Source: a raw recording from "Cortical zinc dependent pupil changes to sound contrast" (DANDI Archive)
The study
The authors play awake, head-fixed mice background sounds of equal mean level but low or high contrast (narrow or wide spread of sound levels), while imaging auditory cortex and filming the pupil. They test the role of synaptic zinc with the chelator ZX1, ACSF vehicle, or mice lacking ZnT3.

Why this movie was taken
It is one of many trials, not chosen for what it shows, and may be uneventful. It is a baseline trial before vehicle infusion in a wild-type C57BL/6J male, 45 days old. Right auditory cortex, two-photon, 5 frames/s; viral GCaMP6f (CaMKII promoter, mainly excitatory neurons) brightens as calcium rises with firing. Left: fluorescence. Right: change from each pixel's 25th percentile in the clip, black -13.5% to white +212.6%; field-wide mottling there can be depth shift, not firing. No sound 0-4 s; random chords at low contrast (50-60 dB) 4-14 s, high contrast (40-70 dB) 14-24 s; then no sound to 33.8 s. Authors' motion-corrected copy, smoothed over three frames, borders cropped; scale not recorded. The eye is not shown; pupil size was measured separately.

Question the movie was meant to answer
Does fluorescence in auditory cortex change with sound or its contrast, and if so when and where?

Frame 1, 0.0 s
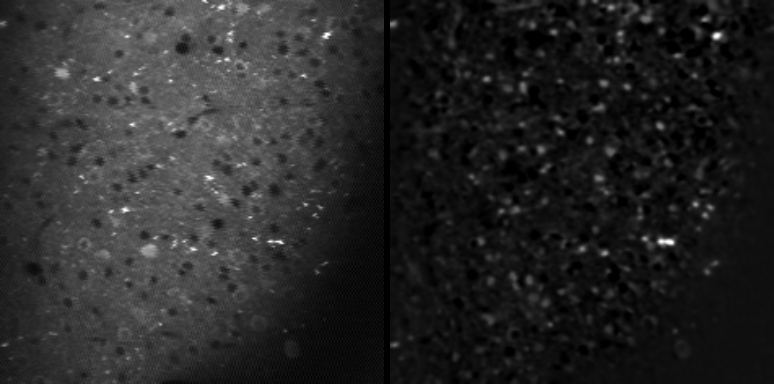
The field is a sheet of auditory cortex in an awake mouse, where excitatory neurons expressing GCaMP6f are embedded in neuropil, the felt of dendrites and axons that gives the diffuse glow. A few cell bodies stand out as rings, because the indicator fills cytoplasm but is usually kept out of the nucleus; a few are filled solid, which can mean very high expression or poor health. The dark round bodies are probably unlabelled neurons, glia or vessels in cross-section, and the small intense specks could be bright processes or autofluorescent deposits.

When a neuron fires, calcium enters through voltage-gated channels and GCaMP6f brightens within a few hundred milliseconds, then fades over about a second. Sound drives these cells through the auditory thalamus and local circuits, and in other work cortical neurons adjust their gain to contrast. This baseline trial tests what chords do before any infusion.

No sound is playing yet. Scattered small spots sit above their own baseline, with the strongest rise at a short streak of specks, so some spontaneous firing is possible. However, many round bodies are simultaneously below baseline, and unlabelled cells should not dim by firing less, so a slight depth shift probably contributes to this mottled pattern.

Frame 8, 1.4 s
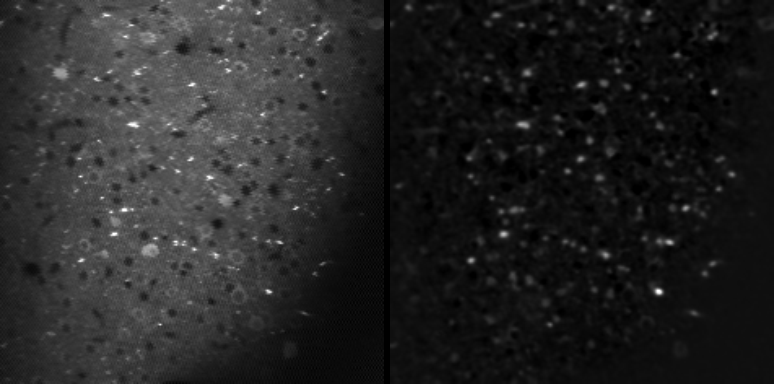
The cortex has most likely shifted in depth relative to the focal plane, so a slightly different slice of the same tissue is now in view. No sound has played, and the awake mouse may have moved or changed posture, though the animal is not shown. Mostly between 0.4 and 1.0 s, ring-shaped neurons come into view near the upper right and in the lower half, while dark elongated profiles, probably vessels, emerge at the upper left. Unlabelled structures cannot appear through calcium entry, and dark bodies change along with the labelled cells.

The large solid cell in the lower half stays visible throughout, probably because its soma spans both depths. The overall mottling weakens, as expected if the tissue is nearing its more usual depth in the clip. The streak of specks I linked to possible firing dims as other specks appear, so it too is better explained by depth. Single neurons may still be firing, but nothing here separates that from the shift.

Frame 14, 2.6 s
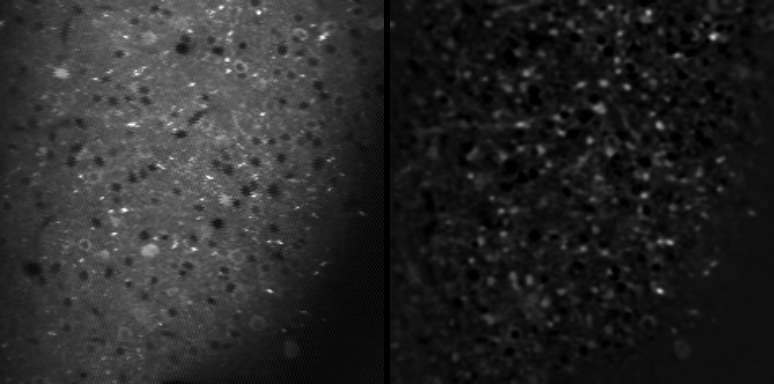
The cortex has probably slipped to another depth in silence, and its neuropil is probably brightening with spontaneous calcium at the same time. The tissue holds nearly steady until 1.8 s, then changes from about 2.0 s, first in the lower half and by 2.6 s across most of the field. Ring-shaped neurons in the lower half fade while others come into view, the elongated vessel-like profile at the left fades, and many unlabelled bodies fall below baseline. Firing cannot darken unlabelled bodies, whereas moving them into the plane can.

From about 2.2 s the diffuse glow also rises nearly everywhere, by about 5% at 2.6 s and most in the central and upper-right neuropil, where thin curved processes, probably dendrites or axons, stand out between the cell bodies. Neuropil calcium pools the processes of many neurons (PMC5519560), so this may be a coordinated burst in the network, perhaps with arousal or movement, but the plane cutting different tissue could contribute. If it is activity, it should fade over a second or so while the cell outlines stay put.

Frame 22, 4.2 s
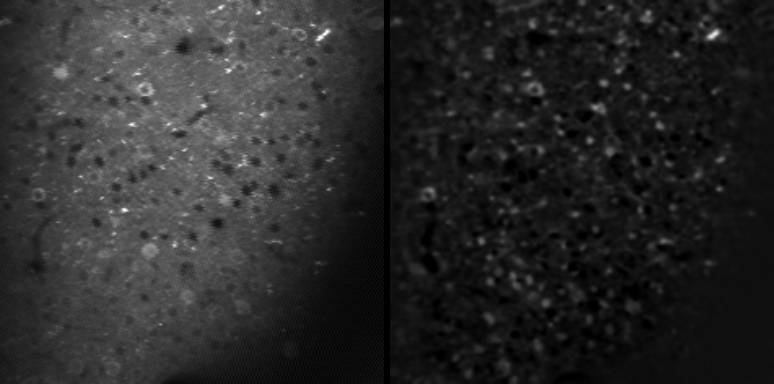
Many neurites across the field probably carried a brief spontaneous calcium rise while the room was still silent. The diffuse glow peaks at 2.6-2.8 s and is back to its earlier level by about 3.4 s, and the branches in the central neuropil fade with it, while neighbouring cell bodies and dark bodies stay put. That meets the test I set, so most of the brightening at 2.6 s was probably activity rather than depth. A short process at the upper right then brightens from about 3.4 to 4.0 s amid stable surroundings, also before sound, and may be another local calcium event.

By 4.2 s, just after the low-contrast chords begin, the glow is climbing again, already about 6% above its level before the chords, and two ring-shaped neurons appear at the left and upper left. None of this can yet be called a sound response: in the same step many unlabelled bodies in the lower half vanish, other cell bodies appear there, and the vessel-like profile at the left sharpens, so the tissue has probably shifted in depth again. The animal may have moved at sound onset, but a chance movement is equally possible.

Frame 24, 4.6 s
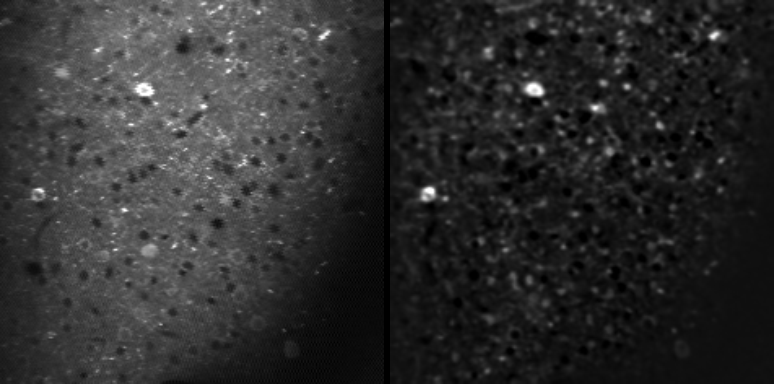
The auditory cortex is probably responding as a population to the start of the low-contrast chords, with two excitatory neurons firing strongly within it. The diffuse neuropil glow, which pools calcium in the processes of many neurons, has climbed about 10% since 4.0 s. It rises over the whole field and most in the upper half. The depth shifts seen in silence came with changes of only a few percent, so most of this is probably calcium.

The neurons at the left and upper left brighten steadily from 4.2 to 4.6 s, the fast rise expected when a burst of spikes lets calcium into the soma. Their cytoplasmic rings intensify in place, while the dark body just below the upper-left neuron barely changes. What I treated at 4.2 s as possibly cells moving into view was therefore probably the start of these calcium rises, blurred in time by the three-frame smoothing.

The tissue is still shifting elsewhere: in the lower half, pale cell bodies fade and unlabelled bodies reappear by 4.6 s. Most somata do not stand out above the glow around them, which fits the sparse somatic responses reported in auditory cortex. The timing suggests a response to sound onset, but arousal or movement at that moment could also contribute.

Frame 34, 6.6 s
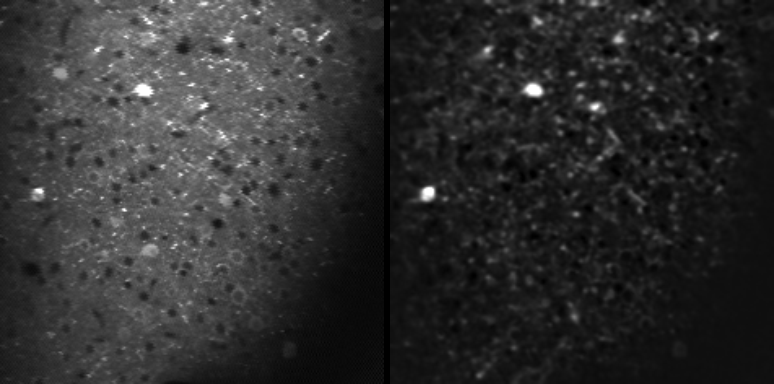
The cortical population stays active about 2.6 s into the low-contrast chords. The diffuse neuropil glow reaches a plateau about 13% above its level before the chords and holds there from about 5 to 6.6 s; the gain is roughly 14-17% in the upper field but only 7-9% in the lower field. That gradient suggests one part of the imaged cortex, or its inputs, is driven harder, though movement or arousal could share the cause.

The two neurons at the left and upper left also remain calcium-loaded. GCaMP6f would fade noticeably within a second or so after one short burst, so they are probably still firing. A bright spot right of the upper-left neuron, perhaps part of a third cell, also rises between 4.2 and 5.0 s and stays raised. The upper-left neuron's nuclear centre fills in by about 5.0 s because the soma exceeds the display range; the left neuron's fills more gradually, so glow from cytoplasm above and below the nucleus or a changed cut may contribute.

The tissue still drifts: the vessel-like profile at the left fades while new ring-shaped neurons appear in the lower half. Two thin processes in the central neuropil become clearer from about 5.0 s and stay visible, so sustained calcium and depth both fit.

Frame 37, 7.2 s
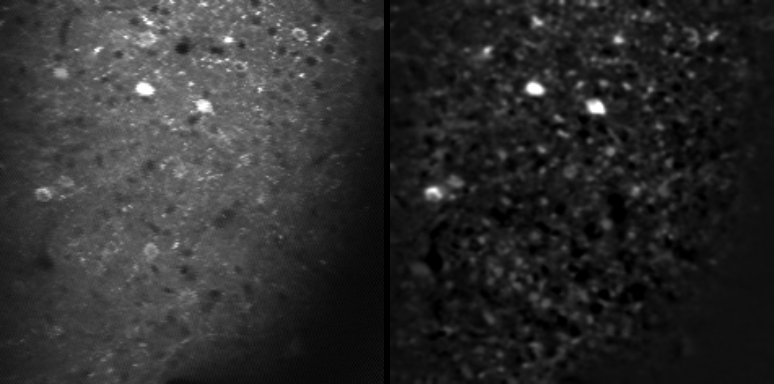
The cortex has probably shifted in depth again, about 3 s into the low-contrast chords with no change of sound condition to explain it. From 7.0 s, and most clearly at 7.2 s, many unlabelled bodies in the middle and lower field disappear together, a vessel-like dark profile emerges at the lower left, and the V-shaped process in the central neuropil fades. The top of the field changes much less, so the tissue may be tilting as well as moving.

The left neuron regains its dark nuclear centre and dims as a pale neighbour appears beside it. This supports the idea that its earlier filled look came partly from the plane cutting nearer the soma's edge; any fall in its calcium cannot be separated from the shift. The upper-left neuron stays bright, probably still firing.

A third neuron, right of the upper-left one, grows from a bright spot into a bright soma between 6.8 and 7.2 s. Firing could drive this, but unlabelled bodies not far below it are changing too, so it may partly be moving into the plane.

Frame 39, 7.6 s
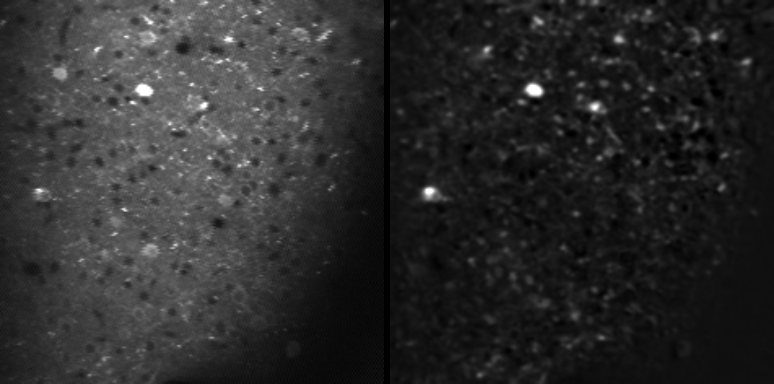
The cortex has probably slipped back toward its more usual depth, still in unchanged low-contrast chords. Between 7.4 and 7.6 s many unlabelled bodies reappear together across the middle and lower field, and the mottling there weakens. A thin dark profile, probably a vessel, shows left of centre only at 7.4 s, as if the plane swept past it.

The third neuron shrinks from a bright soma to roughly the spot seen at 6.8 s. Calcium clearance might dim it this fast, but should leave its outline in place, so its growth and loss were probably largely movement through the plane; it may still be calcium-loaded. The left neuron goes from an open ring at 7.4 s to a smaller filled cap, again favouring a cut nearer the soma's edge.

The upper-left neuron stays bright through both shifts, making it the best candidate for sustained firing. The wider population is quietening: the diffuse glow has slipped from about 13% above its level before the chords at 6.8 s to about 8% by 7.6 s. Adaptation to the continuing chords is a likely reason. It held near 11% at 7.2 s, when the imaged slice had changed drastically, so depth alone is a poor explanation for the earlier rise.

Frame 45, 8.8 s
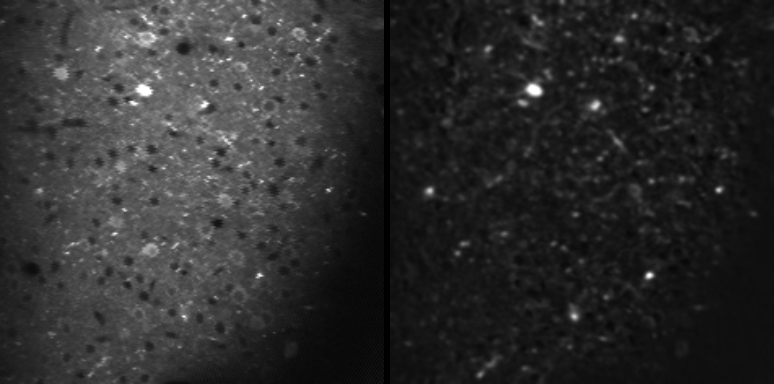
The cortex is drifting more gently in depth, about 4 to 5 s into unchanged low-contrast chords. From 8.0 s the vessel-like profile at the left sharpens, ring-shaped neurons become clearer at the upper right, and the mottling there weakens. By 8.8 s cell edges look serrated, so the tissue may also be jerking sideways.

The left neuron shrinks to a spot by 7.8 s, then dims gradually. A slow fall like this would suit calcium clearance as firing slackens, but its soma may also be leaving the plane. The upper-left neuron stays bright, so it is probably still firing, although its saturated core is narrowing and its calcium may have begun to ease.

Two compact spots in the lower half brighten, the lower to a peak near 8.4 s and the other more gradually to 8.8 s, while the V-shaped process in the central neuropil becomes clearer again. Local calcium or neurites entering the plane could explain these. The diffuse glow across the field also recovers slightly, from about 7% to 10% above its level before the chords, so the population is probably still more active than in silence.

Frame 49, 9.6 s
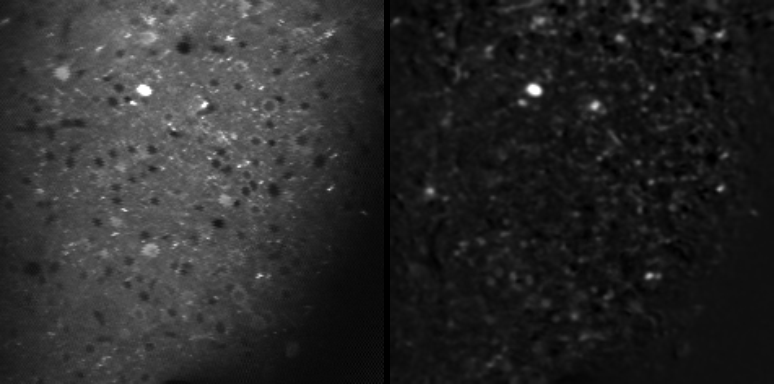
The cortex has probably jolted briefly out of its usual position, about 5 s into unchanged low-contrast chords. After a steady moment to 9.0 s, many unlabelled bodies in the lower half fade and a curved, vessel-like profile emerges at the lower left, strongest at 9.4 s. By 9.6 s the lower field is recovering while the upper right changes and its ring-shaped neuron disappears. If the laser scans downward, one short jolt spanning two frames would produce this order, so the tilt I suggested at 7.2 s is not required.

The brighter compact spot in the lower half becomes a pair at 9.2-9.4 s, probably one structure doubled as smoothing blends displaced frames. The lower spot fades and does not recover by 9.6 s, so calcium clearance or a lasting depth change could explain it.

The left neuron keeps dimming, while the upper-left neuron stays bright through the jolt, again suggesting sustained firing. The field-wide glow falls from about 10% to 6% above its level before the chords, which could be further adaptation, the jolt, or both.

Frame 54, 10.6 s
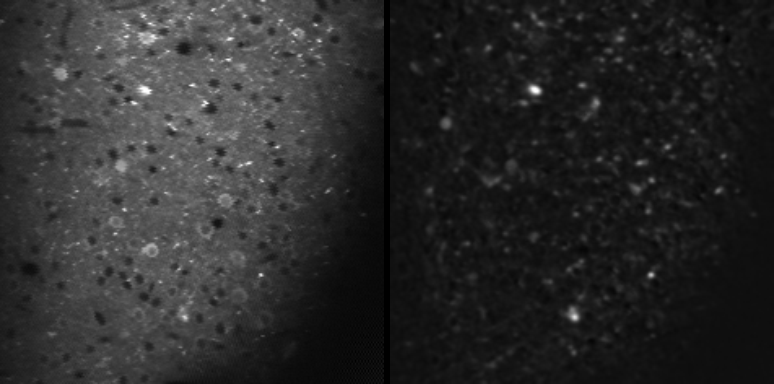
The cortex is settling from the jolt and then drifting gradually to another depth, about 6 to 7 s into unchanged low-contrast chords. The mottling weakens by 10.0 s, and over the next half-second ring-shaped neurons sharpen at the upper right and in the lower half.

The upper-left neuron, bright since just after chord onset, visibly shrinks and dims from about 10.2 s. Its firing may be slackening as calcium is cleared, or its soma may be leaving the plane; the surrounding changes mean these cannot be separated. The third neuron's bright spot fades into a crescent beside a dark body, which is more like a changing cut than simple clearance.

A compact spot low in the field brightens steadily to 10.6 s, probably the one that faded during the jolt. Its rise could be local firing, but depth again competes, as it does for a V-shaped process emerging left of centre. Beneath these isolated changes the field-wide glow stays about 5-7% above its level before the chords, roughly half its early peak, so a weaker population response probably persists.

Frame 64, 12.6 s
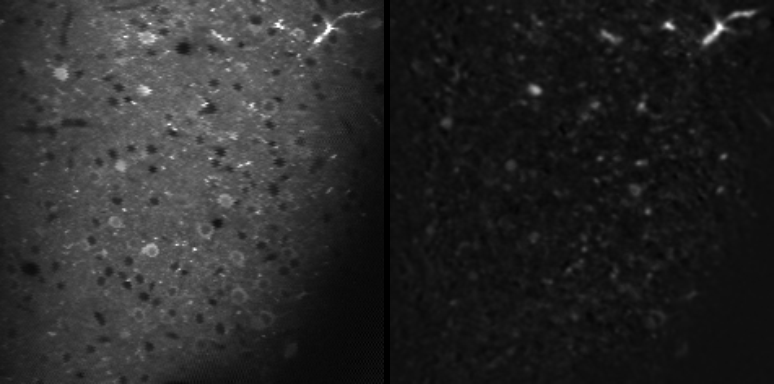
A dendrite near the upper right has probably filled with calcium, about 7 to 8 s into unchanged low-contrast chords. Its thick, branching form is faint at 11.0 s, builds to 11.6 s and is intense by 12.0 s. Its shaft lies where the short process brightened at 3.4-4.0 s, so the same dendrite was probably already active in silence, which weakens any link to these chords. Two short segments nearby brighten too, perhaps branches of the same neuron crossing the plane. The tissue drifts in depth until about 11.6 s, so movement may have helped reveal the onset. By 12.0 s the mottling has cleared and many dark bodies and the vessel-like profile sit much as at 10.6 s, when this dendrite was hardly visible, so calcium is the likelier cause. Its persistence to 12.6 s suggests repeated back-propagating spikes or dendritic spikes; no soma is visibly attached.

The low compact spot and the V-shaped process left of centre fade as the tissue settles, favouring depth for both. The upper-left neuron dims by 12.6 s amid steadier surroundings, so its firing is probably slackening. The field-wide glow also ebbs, to about 4% above its level before the chords, so most of the population response has probably adapted away.

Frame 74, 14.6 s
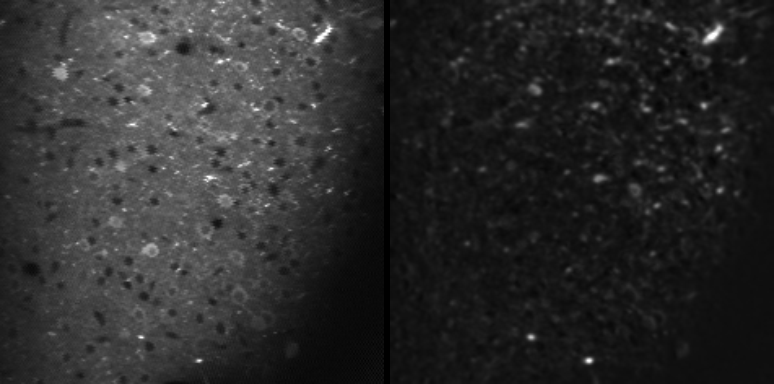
The cortex has probably jolted again around the switch to high-contrast chords at 14 s, and its neuropil has begun to brighten. Unlabelled bodies low in the field fade at 14.0 s and those higher up blur or fade at 14.2 s, the order expected if a downward-scanning laser catches one movement across two frames. A similar shift accompanied the first chord onset, so a reaction to sound is possible, but jolts also occurred mid-sound. The diffuse glow, flat at about 4% above its level in the first silence from 12.6 to 13.8 s, climbs to about 7% by 14.6 s. This may be the start of a population response to the new contrast, although the movement or arousal could drive it too.

The dendrite near the upper right keeps its branched form to about 13.8 s, consistent with repeated calcium entry. Its other branches vanish during the jolt as nearby ring-shaped neurons sharpen, so they have probably left the plane, while the short stretch that remains brightens strongly by 14.6 s, through fresh calcium or a more central cut.

Two compact spots low in the field intensify from about 14.0 to 14.6 s while surrounding dark bodies return to place, making local calcium plausible. Many specks brighten toward the upper right, but depth still competes there. Somata do not rise widely above the glow around them.

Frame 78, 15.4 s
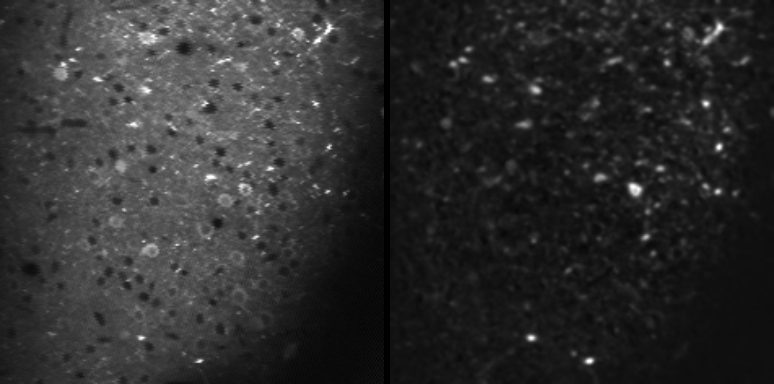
The cortical population is probably responding to the first second or so of high-contrast chords. The diffuse neuropil glow keeps climbing, from about 7% at 14.6 s to 10% at 15.4 s above its level in the first silence, and it rises across the field, again most in the upper half.

An excitatory neuron right of centre is probably firing within it. Its soma is a faint ring at 14.6 s, brightens sharply by 15.0 s and keeps rising to 15.4 s. A small depth shift between 14.8 and 15.0 s may exaggerate the first step, but the later rise occurs in place while neighbouring dark bodies hold still, so continued calcium entry explains it better. A beaded line below the soma brightens too and could be its dendrite, though no connection is visible. The upper-left neuron, active at the first chord onset, brightens modestly again, but its changing outline leaves depth possible.

Two spots toward the right edge also intensify, and the two low spots stay bright, suggesting sustained local calcium. The upper-right dendrite regains part of its fork by 15.4 s, supporting departure from the plane rather than clearance as the reason its branches vanished. Contrast could have recruited this activity, but one switch, with a jolt at the same time, cannot show it.

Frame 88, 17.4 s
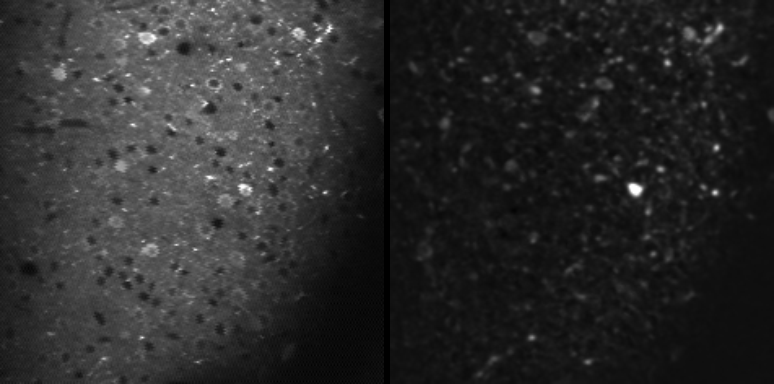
The excitatory neuron right of centre is probably still firing more than 3 s into the high-contrast chords. Its soma flattens at 15.8-16.0 s, shows a ring at 16.4 s as the plane probably cuts it differently, then stays bright to 17.4 s. That outlasts GCaMP6f's decay after one burst, so repeated spiking is likely. The beaded line below extends toward the soma from 15.8 s, strengthening the dendrite idea, though no join is visible.

A second neuron, above it, brightens as a ring around a dark centre from 15.8 s, peaks near 16.4 s and partly fades by 16.8 s. A short burst fits, but a depth shift could contribute. That centre looked like an unlabelled body at 15.4 s, so some bodies I called unlabelled are probably nuclei of dim, labelled neurons.

The two low spots fade gradually, one from about 15.2 s and the other from about 15.8 s, while tissue around them is fairly steady, which suits calcium clearance. The field-wide glow crests near 15.8 s, about 11% above its level in the first silence, and eases to about 7% by 17.4 s, so the population response to the switch is probably already adapting. Serrated cell edges by 17.4 s suggest continuing sideways movement.

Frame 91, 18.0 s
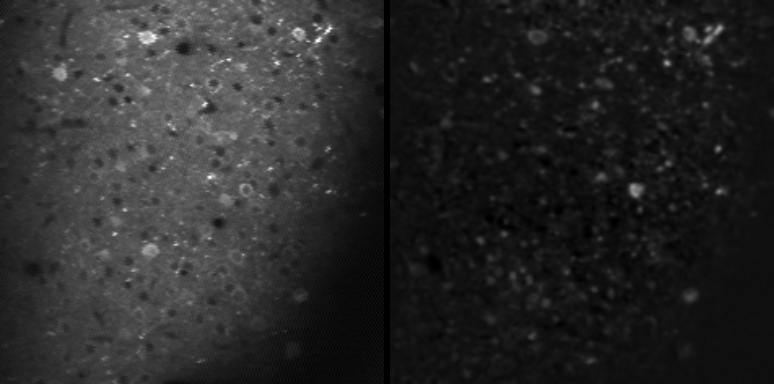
The cortex has probably jolted again about 4 s into unchanged high-contrast chords, so no sound switch explains it. Many unlabelled bodies in the middle and lower field begin to fade at 17.6 s, largely vanish at 17.8 s and partly return by 18.0 s, while the upper field, including the upper-right dendrite, barely changes. The change starts abruptly along a line across the field, which suits a brief movement caught partway through one scan better than tilt. A pale soma toward the lower right comes and goes with the jolt, so it probably crossed the plane rather than fired.

The excitatory neuron right of centre dims sharply by 17.8 s and by 18.0 s is an open ring with a dark nuclear centre. The jolt has probably changed where its soma is cut, but the weaker cytoplasmic ring also leaves room for slackening firing and calcium clearance. Its possible dendrite fades too, with the same ambiguity. The field-wide glow drops from about 7% to 4% above its level in the first silence, partly with the jolt and partly, it seems, as the population response wanes.

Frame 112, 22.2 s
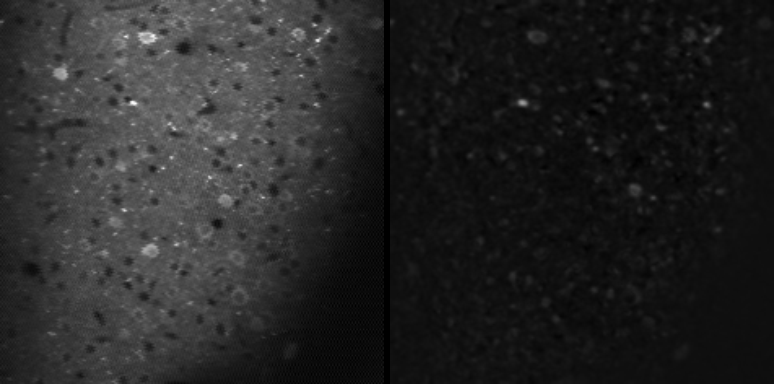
A brief calcium rise has probably passed through a neuron in the upper-middle field, about 7 s into unchanged high-contrast chords. This is the cell above the right-of-centre neuron that also brightened near 16.4 s. Its ring is faint at 20.0 s, bright at 20.8 s and mostly faded by 21.6 s, a time course that suits a short spike burst followed by clearance. The bright ring keeps its dark nuclear centre while the surroundings are steady, favouring firing over a changed cut, and its recurrence in one trial shows how loosely single cells follow the sound.

The excitatory neuron right of centre recovers only partly by 18.8-19.4 s, so its dimming at 18.0 s came partly from the jolt and partly from real clearance. It then declines unevenly to a faint ring by 22.2 s; firing has probably slackened although the chords continue. The upper-right dendrite fades mainly by 19.4 s, through clearance or drift.

The field-wide glow shrinks from about 4% to within 1% of its level in the first silence by 22 s, while the chords still play, so the population response has probably adapted almost fully. At 19.0-19.6 s the tissue closely matches its position at 15.2-16.0 s yet glows less, so most of that earlier brightening was calcium rather than depth. A compact spot left of centre appears by 21.6 s and intensifies to 22.2 s, but a tissue shift near 21.6 s leaves its cause uncertain.

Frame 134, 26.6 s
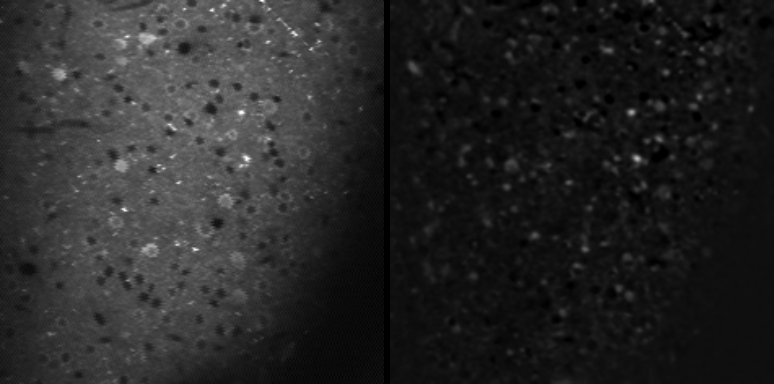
The cortex is probably swinging between a few recurring depths as the high-contrast chords end at 24 s and silence returns. Much of the pattern at 23.0 s, including a V-shaped process near the centre, reappears at 25.8 s after largely vanishing at 25.2 s, so position explains it better than firing. At 24.4 s cell outlines blur and nearby processes look doubled, indicating a jolt. Jolts near all three sound transitions hint at a reaction, but mid-sound jolts weaken that link.

Matched depths give a fairer test of calcium. The compact spot left of centre is weaker at 25.2 s than at 22.2 s, and the right-of-centre neuron's crescent is fainter at 25.8 s than at 23.0 s. Both have probably cleared calcium; the neuron's decline began before the chords ended.

By 26.6 s two spots right of centre brighten as unlabelled bodies darken and a beaded neurite sharpens at the upper right, so depth probably contributes. No widespread sound-offset response appears.

